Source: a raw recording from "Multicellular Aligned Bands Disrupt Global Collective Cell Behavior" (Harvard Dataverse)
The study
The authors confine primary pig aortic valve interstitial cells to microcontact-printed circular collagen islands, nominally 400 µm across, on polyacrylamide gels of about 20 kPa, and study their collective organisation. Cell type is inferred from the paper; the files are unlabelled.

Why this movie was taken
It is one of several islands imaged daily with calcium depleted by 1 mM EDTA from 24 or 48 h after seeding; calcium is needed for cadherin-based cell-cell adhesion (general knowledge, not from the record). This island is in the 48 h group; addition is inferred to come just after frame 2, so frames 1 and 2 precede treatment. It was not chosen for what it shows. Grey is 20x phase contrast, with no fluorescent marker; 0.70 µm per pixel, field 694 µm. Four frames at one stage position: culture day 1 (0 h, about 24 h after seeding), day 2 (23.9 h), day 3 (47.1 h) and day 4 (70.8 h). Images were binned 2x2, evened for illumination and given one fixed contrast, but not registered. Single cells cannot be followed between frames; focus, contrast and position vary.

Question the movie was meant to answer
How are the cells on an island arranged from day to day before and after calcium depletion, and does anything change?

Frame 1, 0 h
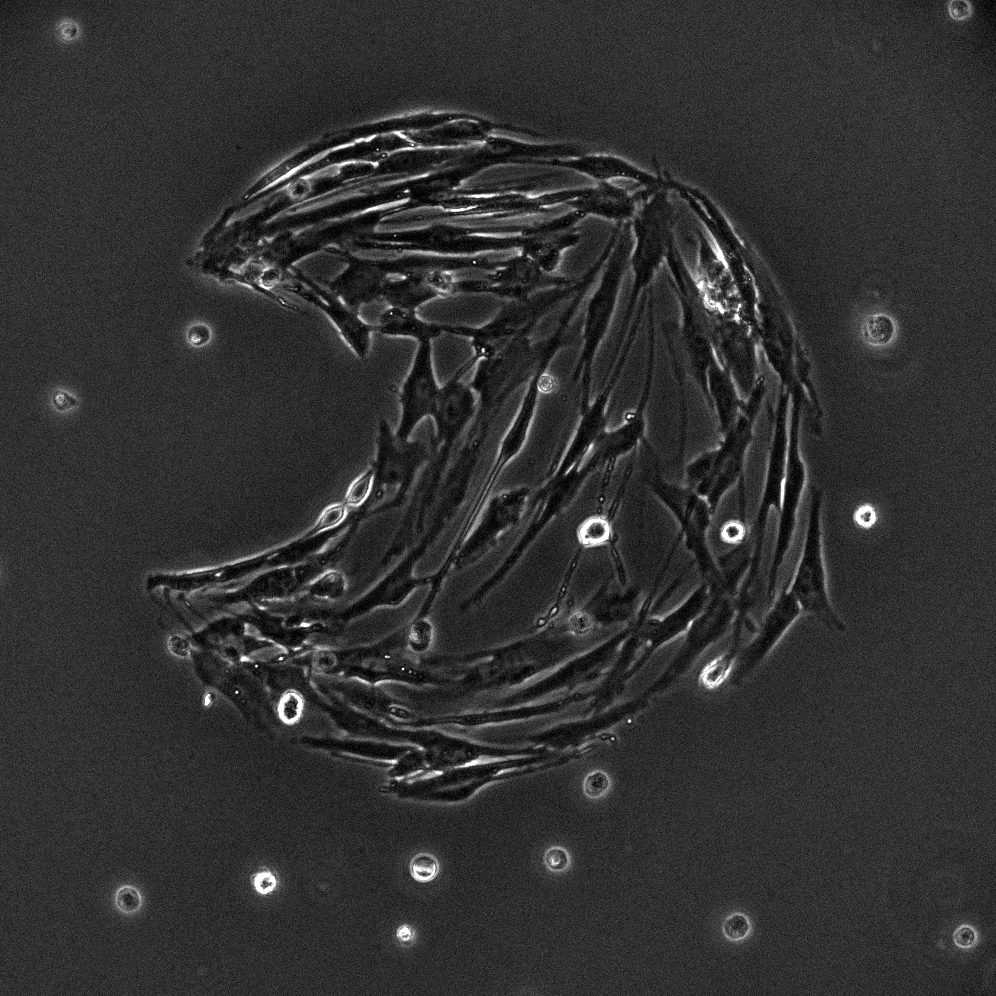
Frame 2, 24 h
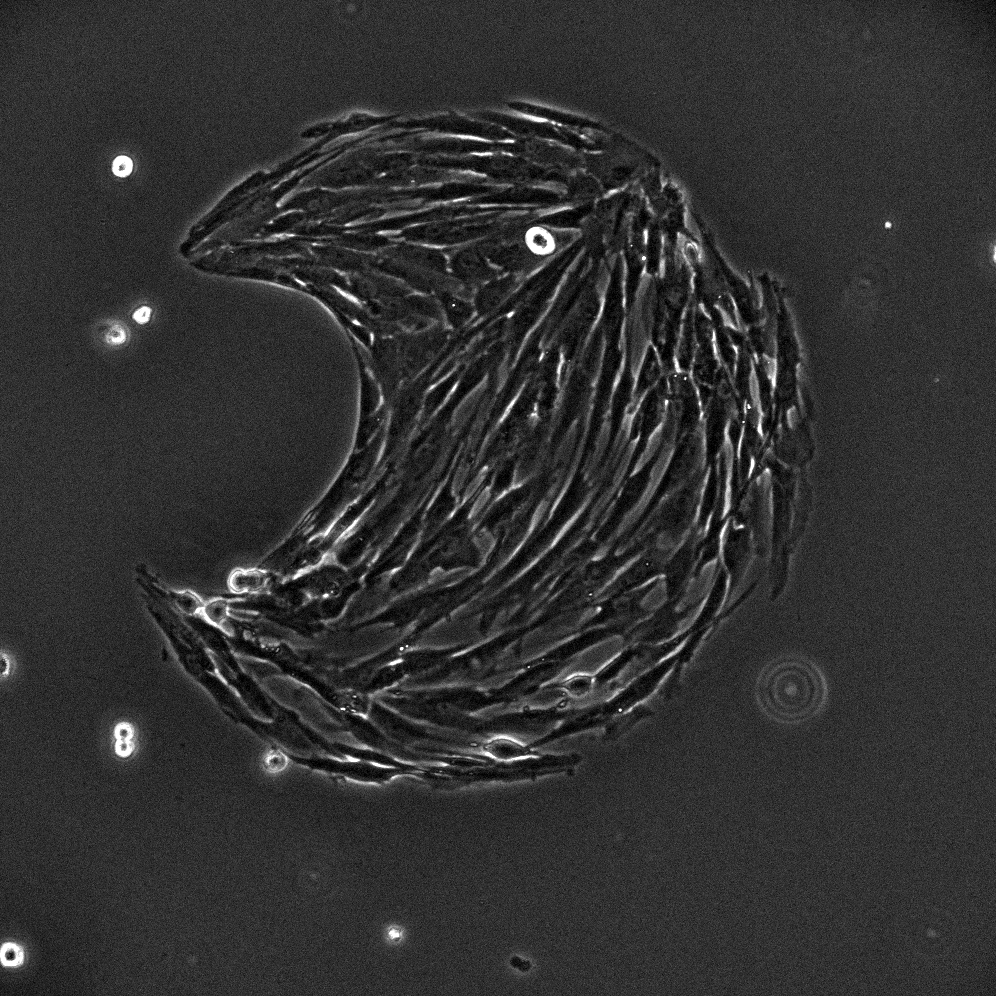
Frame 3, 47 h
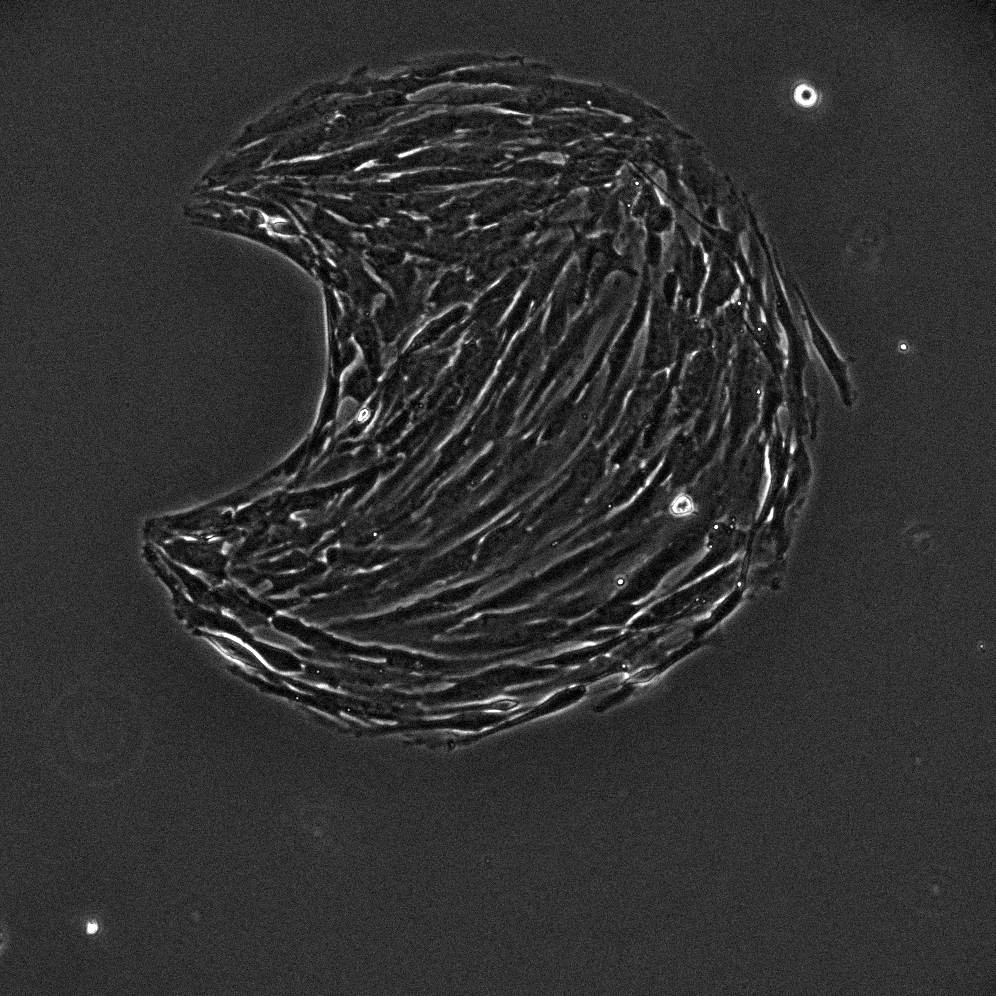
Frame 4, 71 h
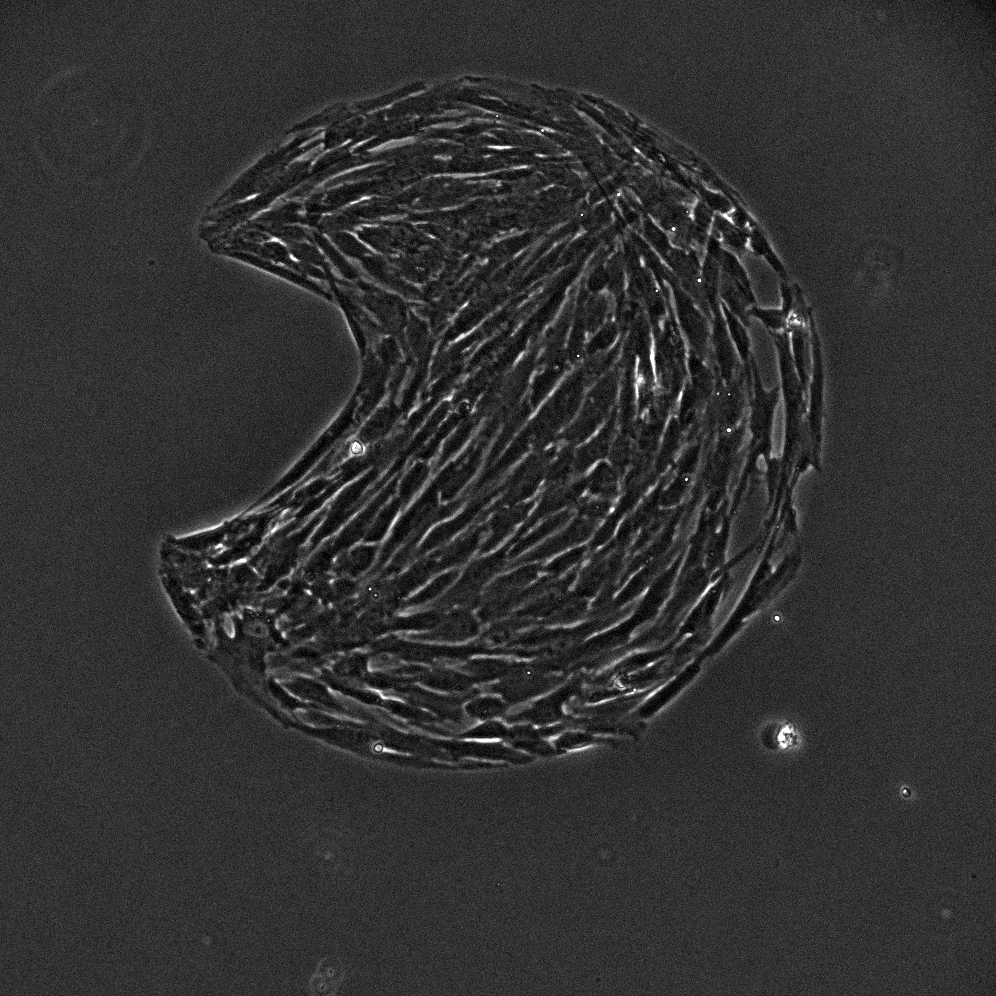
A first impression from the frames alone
A possible three-way orientation defect paired with the upper right junction. Frames: from 24 h, cells in this pocket are broader, less elongated and less ordered than elsewhere. Three directions meet there: upper-lobe cells running to the right, central fan cells running down to the lower tip, and edge cells following the notch. The notes describe the upper right convergence but not this counterpart. Established: a nematic layer aligned along its boundary has a fixed total defect charge, so an extra convergence must be balanced elsewhere. Inference: the two sharp tips could carry the charge the boundary needs, leaving the fan junction and this pocket as a plus/minus pair. The pocket would then help explain why the junction neither disappears nor leaves the island.

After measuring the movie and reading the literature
Notched cell island holds a paired alignment fault
On one collagen disc with a bite missing, valve cells meet from three directions just inside the bite in 3 of 3 daily images from day 2, and this three-way fault offsets a fan-like fault on the far side, though nothing shows that it holds the fan in place.

Three tests the claim needs are missing or mixed. No second notched island was available, the charge at the tips was not measured directly, and the round-island control gave the expected total of +1 in only 5 of 11 frames, the rest mostly having a joined or broken mask.

What is seen is clear. Valve interstitial cells here occupy a disc with a bite missing. From culture day 2 the upper-lobe cells, the central fan and the cells lining the bite meet in a pocket just inside the concave edge. Orientation turns by minus half a turn around it on a 28 um loop in 84 of 84 analysis settings in each of 3 of 3 frames, including settings with the bright edge masked. Bootstrap agreement is 93, 100 and 100 of 100; random interior loops give this under 1% of the time. Wider loops agree less well in frame 2 (57% at 70 px), where fine smoothing splits the core. Local order is among the lowest on the island, but texture is clearly flatter only in frame 2, and cell width was not measured. On day 1 holes lie here and the reading is unreliable.

The pairing is supported. The fan junction carries +1/2, and winding just inside the outline is zero in 22 of 27 readings. The inference is that the two sharp tips absorb the missing charge. A passive nematic model in the measured outlines keeps the observed pair in 3 of 3 cases, but from random starts keeps a pair in only 14 of 24 runs, with the negative point near the observed pocket in 7 of those 14 and in none for the frame 3 outline. Frame 4 also has an extra pair at the lower tip.

The last step, that the pocket explains why the junction persists, is not supported. A neutral pair may annihilate, and the pair-free state has lower model energy in all three outlines. Metastable trapping, perhaps set by how the day 1 holes closed, is likelier but untested. The pair precedes the inferred EDTA addition. Its separation may shrink (199, 180, 153 um), with overlapping intervals.

The physics is known: a calculation for spindle cells in a three-lobed domain has three +1/2 points, one -1/2 and two possible end states (PMC8767198). The source paper could not be opened; its record does not mention this. What remains is one measured example. Deliberately notched islands, treated and untreated, with actin staining would test it.

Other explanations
1. Flat, isotropic cells with no true defect (about 7%): coherence is low even at 5 px, so the core is partly disordered; but the 28 um loop reads -1/2 in 84 of 84 settings per frame and the director turns in the trefoil sense, with small wobbles in frames 2 and 4.
2. Image processing (about 3%): each frame is a single phase image, not a projection. Binning, background division and fixed contrast cannot easily rotate orientations; smoothing can create or merge defects, and does split the frame 2 core. The net sign survives removal of 12 or 24 px of edge halo, smoothing changes and half-pixel splits.
3. Late closure of day 1 holes leaving disorder here (about 50% as a contributor, not exclusive): holes and thin bridges lie here in frame 1. This could select which state formed; untested.
4. Calcium depletion as cause (under 5%): the pair is already there in frame 2, before the inferred addition.
5. Active stresses setting position: not testable, no flow or force data; the imperfect passive placement leaves room for it.

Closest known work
Nearest: PMC8767198 (opened), theory of spindle-cell alignment in non-circular shapes. Same: tangential alignment, charge sum +1, +1/2 near lobe tips; its three-lobed domain with three +1/2 and one -1/2 has two equilibria, pair annihilated or kept. This matches our state if tips count as +1/2. Differs: smooth symmetric shapes, calculation only, corners left to future work; it says its numerical results are not experimentally confirmed. It also cites the Duclos et al. experiment with two +1/2 in discs. Left as new: one accidental, sharp-tipped example in valve cells, followed on three days.
PMC10372565 (opened in part): fibroblasts at ridge-imposed +1 and -1 defects; its model has cells at the -1 core more elongated than further away. Differs: integer charge imposed by ridges; our -1/2 core looks less oriented.
PMC9637202 (opened in part): negative defects accumulate at walls of confined active nematics regardless of curvature. Differs: another, flowing system.
PMC5789434 (abstract only): geometry-controlled nematic defects.

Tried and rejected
Frame 1 as an earlier sighting: not robust because of holes. A2_ROI3 f4 as a second crescent: contracted, thin band with a -1/2 elsewhere. Pocket as the reason the junction stays: not supported. Shrinking separation as a firm result: intervals overlap. Round islands as a clean 'no negative defect' control: withdrawn, since several show short-lived or scale-dependent -1/2 points and only 5 of 11 frames give +1. The model may not be fully converged.

